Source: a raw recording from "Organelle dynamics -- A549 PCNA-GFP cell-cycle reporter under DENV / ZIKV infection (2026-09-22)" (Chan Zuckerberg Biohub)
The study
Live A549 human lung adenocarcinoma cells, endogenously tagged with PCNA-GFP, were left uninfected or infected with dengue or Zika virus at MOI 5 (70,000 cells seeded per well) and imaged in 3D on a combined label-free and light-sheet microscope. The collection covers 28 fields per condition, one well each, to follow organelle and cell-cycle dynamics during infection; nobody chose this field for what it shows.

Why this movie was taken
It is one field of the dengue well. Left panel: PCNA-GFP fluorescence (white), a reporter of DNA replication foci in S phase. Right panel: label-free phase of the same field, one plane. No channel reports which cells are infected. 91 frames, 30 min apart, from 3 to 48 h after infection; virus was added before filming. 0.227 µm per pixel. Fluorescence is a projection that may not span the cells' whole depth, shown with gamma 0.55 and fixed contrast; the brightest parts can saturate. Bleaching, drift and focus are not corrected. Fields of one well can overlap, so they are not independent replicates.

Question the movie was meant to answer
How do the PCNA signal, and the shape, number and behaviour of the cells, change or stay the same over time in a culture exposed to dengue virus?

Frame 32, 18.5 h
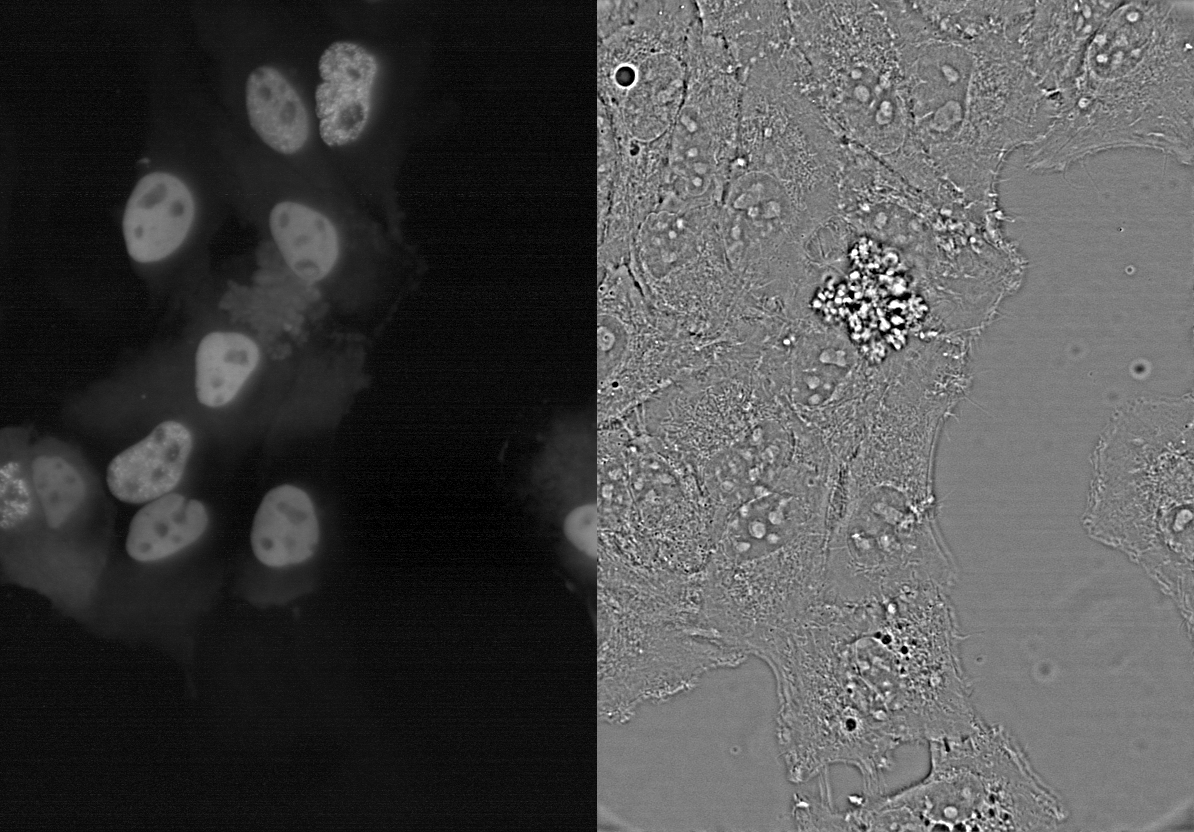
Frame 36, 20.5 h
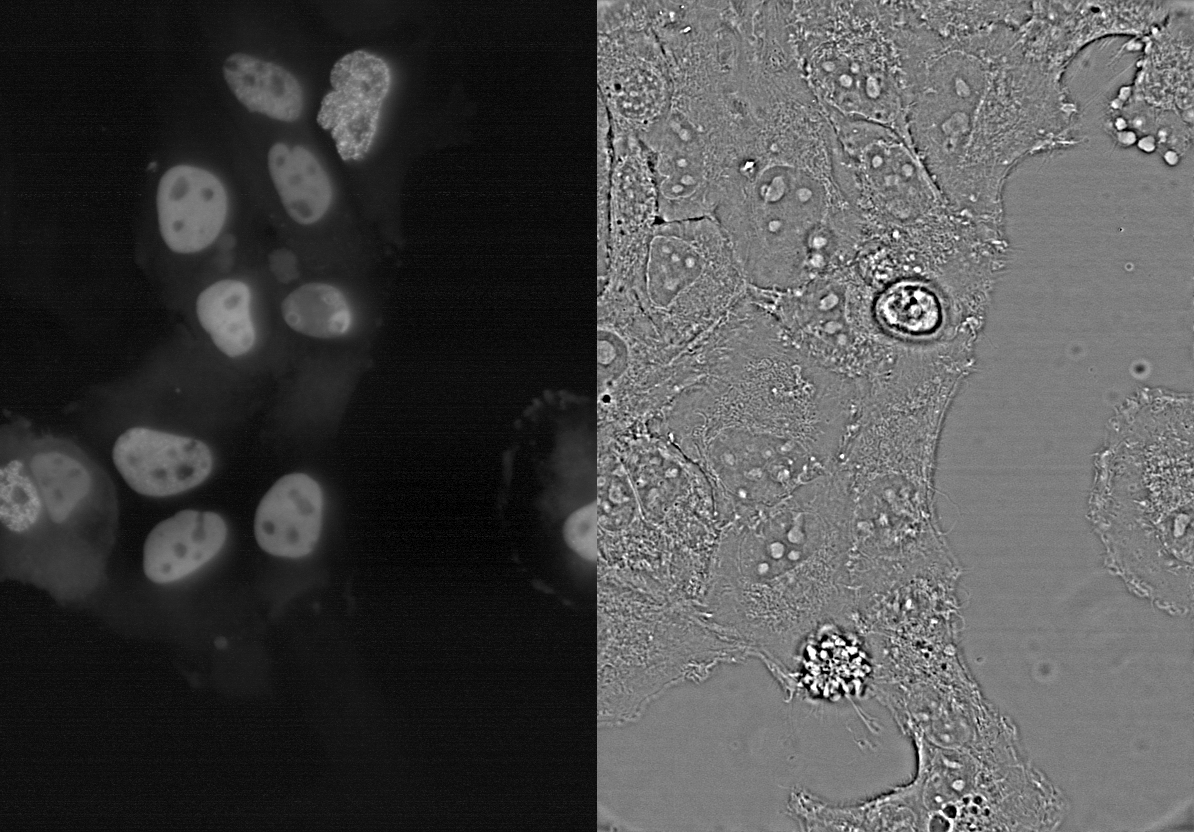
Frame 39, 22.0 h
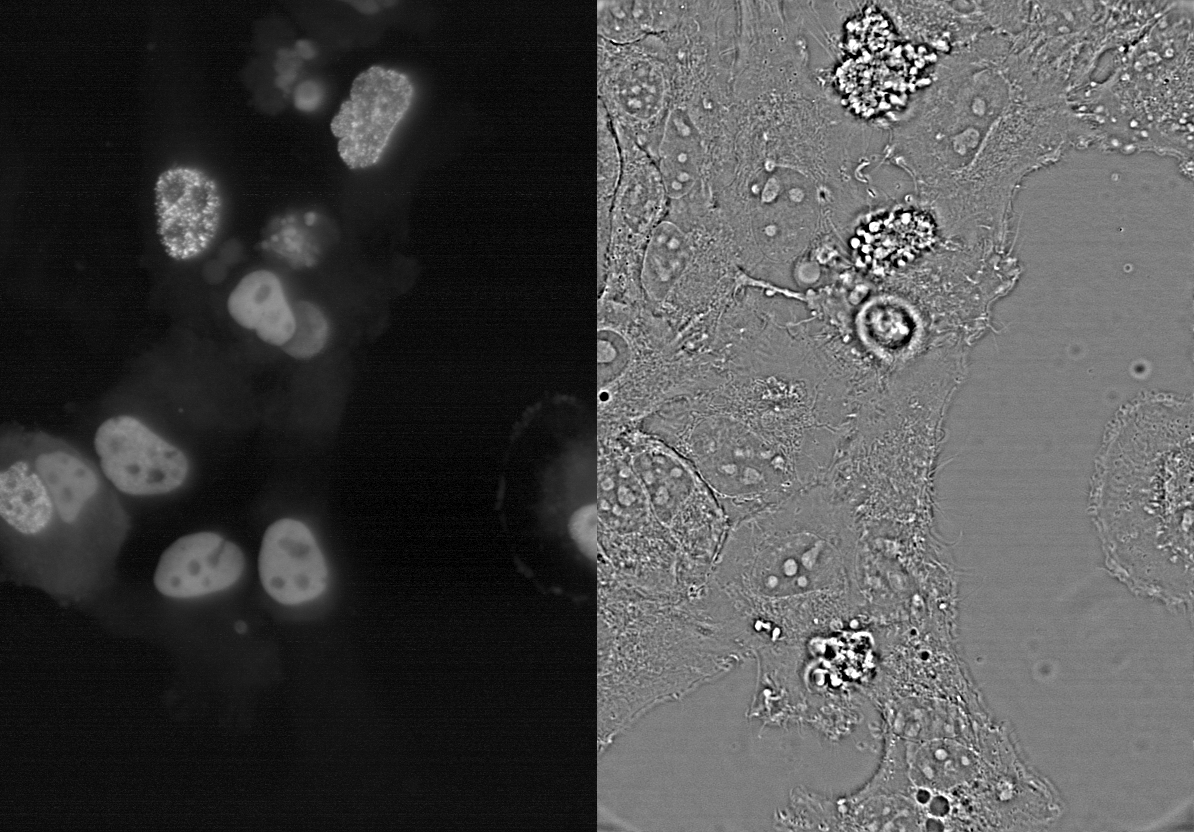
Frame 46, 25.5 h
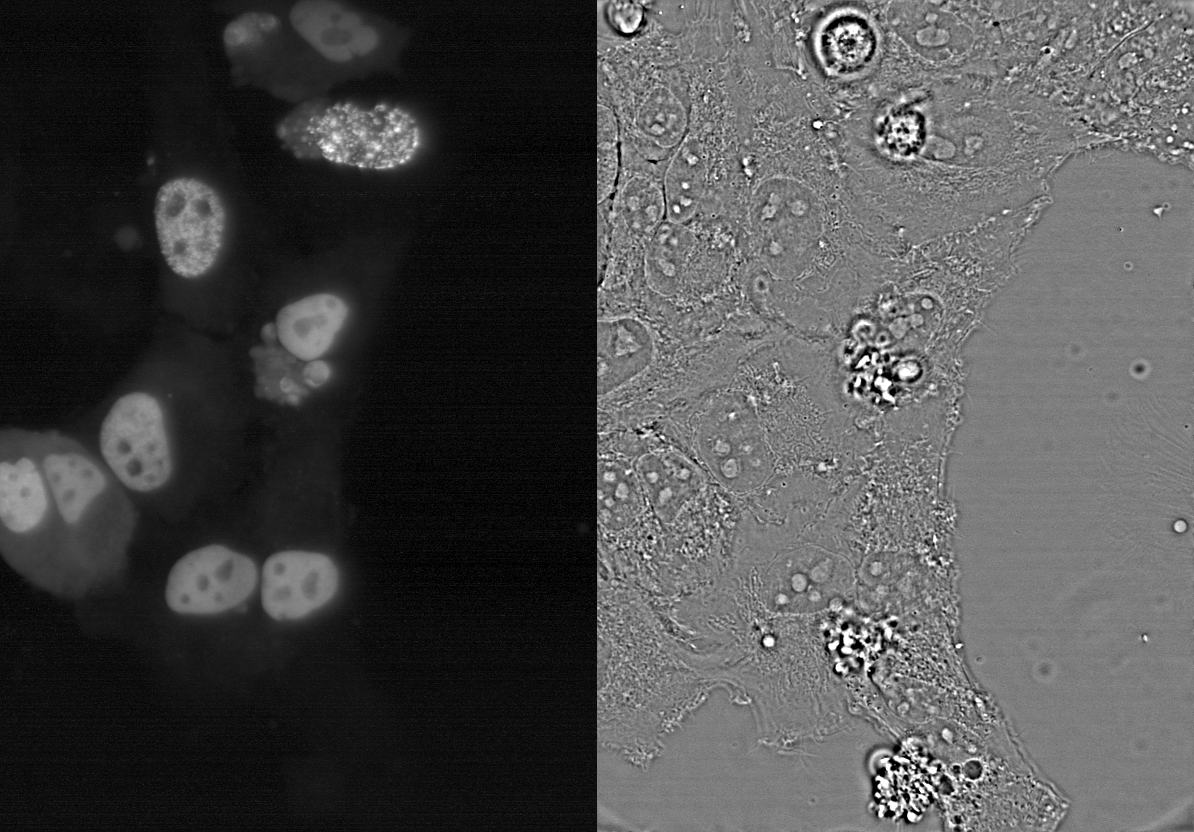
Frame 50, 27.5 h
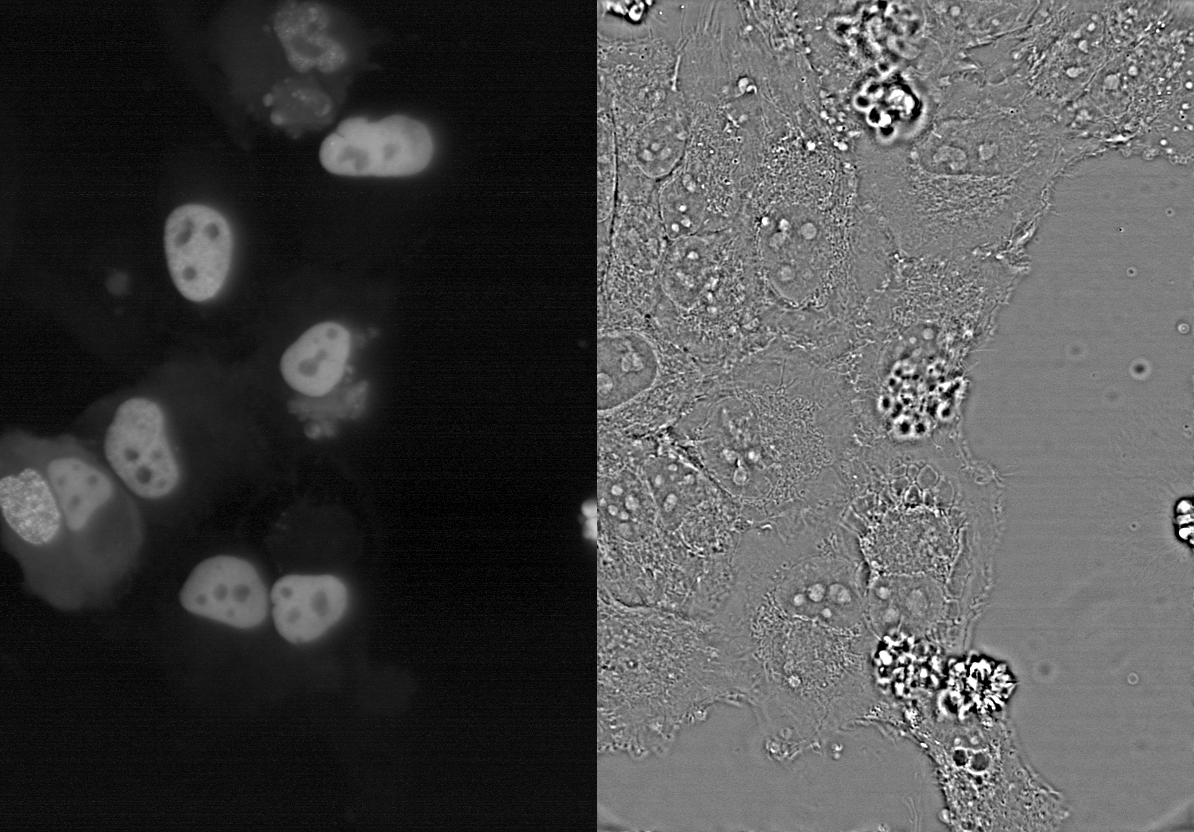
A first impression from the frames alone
Replication foci flare for under about 2 h, then the nucleus stays faintly mottled for about 30 h with no late-S pattern or division. Seen: the nucleus is full of bright PCNA foci at 18.0 h, much fainter by 18.5-19.5 h, and only weakly grainy to 48.0 h, with an intact outline and nucleoli. Known: a normal S phase passes through rim and coarse late-S patterns over many hours, so 1-2 h of foci cannot copy the genome. Inference: the cell fired origins and then unloaded or thinly spread its clamps, entering a long-lived under-replicated state rather than dying at once. Continuous replication at sites too fine to resolve is the main alternative.

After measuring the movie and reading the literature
DNA-copying sites vanish early in three cells
In one dengue-exposed field, 3 of 7 cells seen starting to copy their DNA lost the visible copying sites within about two hours, and one of these lived 30 more hours without dividing; none of 13 such starts in two uninfected fields did this, but whether copying stopped, and whether the virus was the cause, was not tested.

No marker here reports infection, DNA synthesis or DNA content, so what follows is about visible PCNA foci.

A cell entering S phase loads PCNA at many sites. In two uninfected fields, 13 nuclei were seen starting: a bright flare, then dimming over 3-4 h. All 8 followed for 12 h or more went on to the late rise; the other 5 were cut off while looking normal.

The reported nucleus differed. Born at about 10.5 h, it was full of foci at 18.0 h (texture 0.180) and nearly smooth at 18.5 h (0.075), with no late pattern or division to 48 h. Its claimed thirty-hour mottling is not separable by measurement from neighbours that never showed S-phase foci.

Two more nuclei in this field also lost foci within 2 h: one at 17.5 h, dead by about 21.5 h, and the probable sister at 22 h, whose foci partly returned before it died. That is 3 of 7 starts here, but 0 of 8 in the two other dengue fields: 3 of 15 against 0 of 13 in controls, which chance could give (about 0.14). Two others in the main field finished normally. In the other dengue fields four nuclei faded slowly, after 5-9 h; two of these had an unchecked later rise in texture, so only two are clean. Fields may overlap and there is one well per condition.

Could the display have made this? Frame 31 is unsaturated and unduplicated, and neighbours keep crisp foci in the same frames, so a global change is excluded. But the movie is a reduced projection that may miss part of a nucleus, and very fine foci would blur into mottle. Sampling every 30 min limits timing.

The best explanation, inferred, is that replication stopped or fell sharply and clamps came off. Hydroxyurea does this in minutes (PMC11765805), the nearest paper opened; what is left as new is seeing it without a drug in a virus-exposed culture. Infection is a plausible trigger: dengue-4 in A549 raises p-eIF2alpha after 12 h and arrests translation (PMC10653888). That cause is untested.

Against this reading, nuclear area and total PCNA rose after the flare about as in controls, which fits continued replication, although the baseline was distorted by squeezing. Ill health of this field, or of one lineage (two of three cases are probable sisters), is also possible.

The record reports none of this, and searches found no dengue-linked loss of replication foci. Scoring all 28 fields per condition comes first, then EdU, DNA content and viral antigen.

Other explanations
1) Replication continuing at sites too fine or dim for this reduced projection, about 25%. For: mottle by eye to about 24 h; area rose from about 3,700 to 5,200 px; total PCNA rose 1.42/1.65/1.46 fold at 4/8/12 h, inside or near the control range. Against: the baseline was a squeezed trough (total already 1.17e6 at 14 h, no higher at 23 h), and controls of similar brightness show resolvable mid- and late-S foci.
2) Reversible intra-S stall from nucleotide shortage or DNA damage rather than translation shut-off: one form of the best explanation, not separable here; the sister's partial return of foci fits it.
3) Light damage or ill health of this field or well, independent of virus, about 20%. For: all 3 rapid cases are in one field with much cell death. Against: control S phases ran to completion under the same imaging.
4) Lineage defect, about 15%. For: 2 of 3 rapid cases are probable sisters. Against: the third comes from another division.
5) Cell leaving the projected depth, or another display or tracking artefact, about 5%.
6) A repair-type PCNA burst rather than S entry, about 5%; the flare looks like control S entry.
Percentages overlap and are judgements.

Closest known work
NEAREST: PMC11765805 (opened, passages read): live PCNA/RPA1 imaging; hydroxyurea removes PCNA from foci within minutes and foci return on restart. Same: foci vanish in S phase and can return. Differs: drug, no virus. Left as new, if it holds: such a loss in an untreated, virus-exposed culture (3 nuclei), with one cell surviving 30 h without division.
PMC10653888 (opened, passages read): DENV4 in A549 gives PKR-dependent p-eIF2alpha after 12 h, peaking at 24 h, with translation arrest; Zika does not arrest translation. Same: cell line, virus species, timing. Differs: no DNA replication readout in the passages read.
Not opened, abstracts only: PMC9606669 (Zika, double-strand breaks in neural progenitors); PMC9469085 (Neospora, S-phase arrest with PCNA S-subphases); PMC8265652 (Zika in A549, unfolded protein response); PMC9235186 (duck hepatitis A virus, more S-phase cells). These make virus- or parasite-linked S-phase arrest a known kind of effect.
No retrieved paper showed loss of PCNA foci in tracked dengue-exposed cells; the search covers only titles and abstracts of open papers.

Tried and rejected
CV thresholds alone gave false S onsets from dying debris, overlaps and an image-edge cell (other6 track 33); removed after galleries and frame views. A distinct 30 h mottled state was rejected. Nuclear area and total PCNA as proxies for S progress did not separate the hypotheses and, taken at face value, favour continued progress. My earlier statement that four nuclei in other dengue fields faded is narrowed to two clean ones, since two showed a later unchecked texture rise. The later texture rise of the 12.0 h other2 cell (0.17 at 40.5-48 h) coincides with a single bright spot, not S-phase foci. Sister identity is probable only: nuclei of two divisions lie close at 11-12 h.

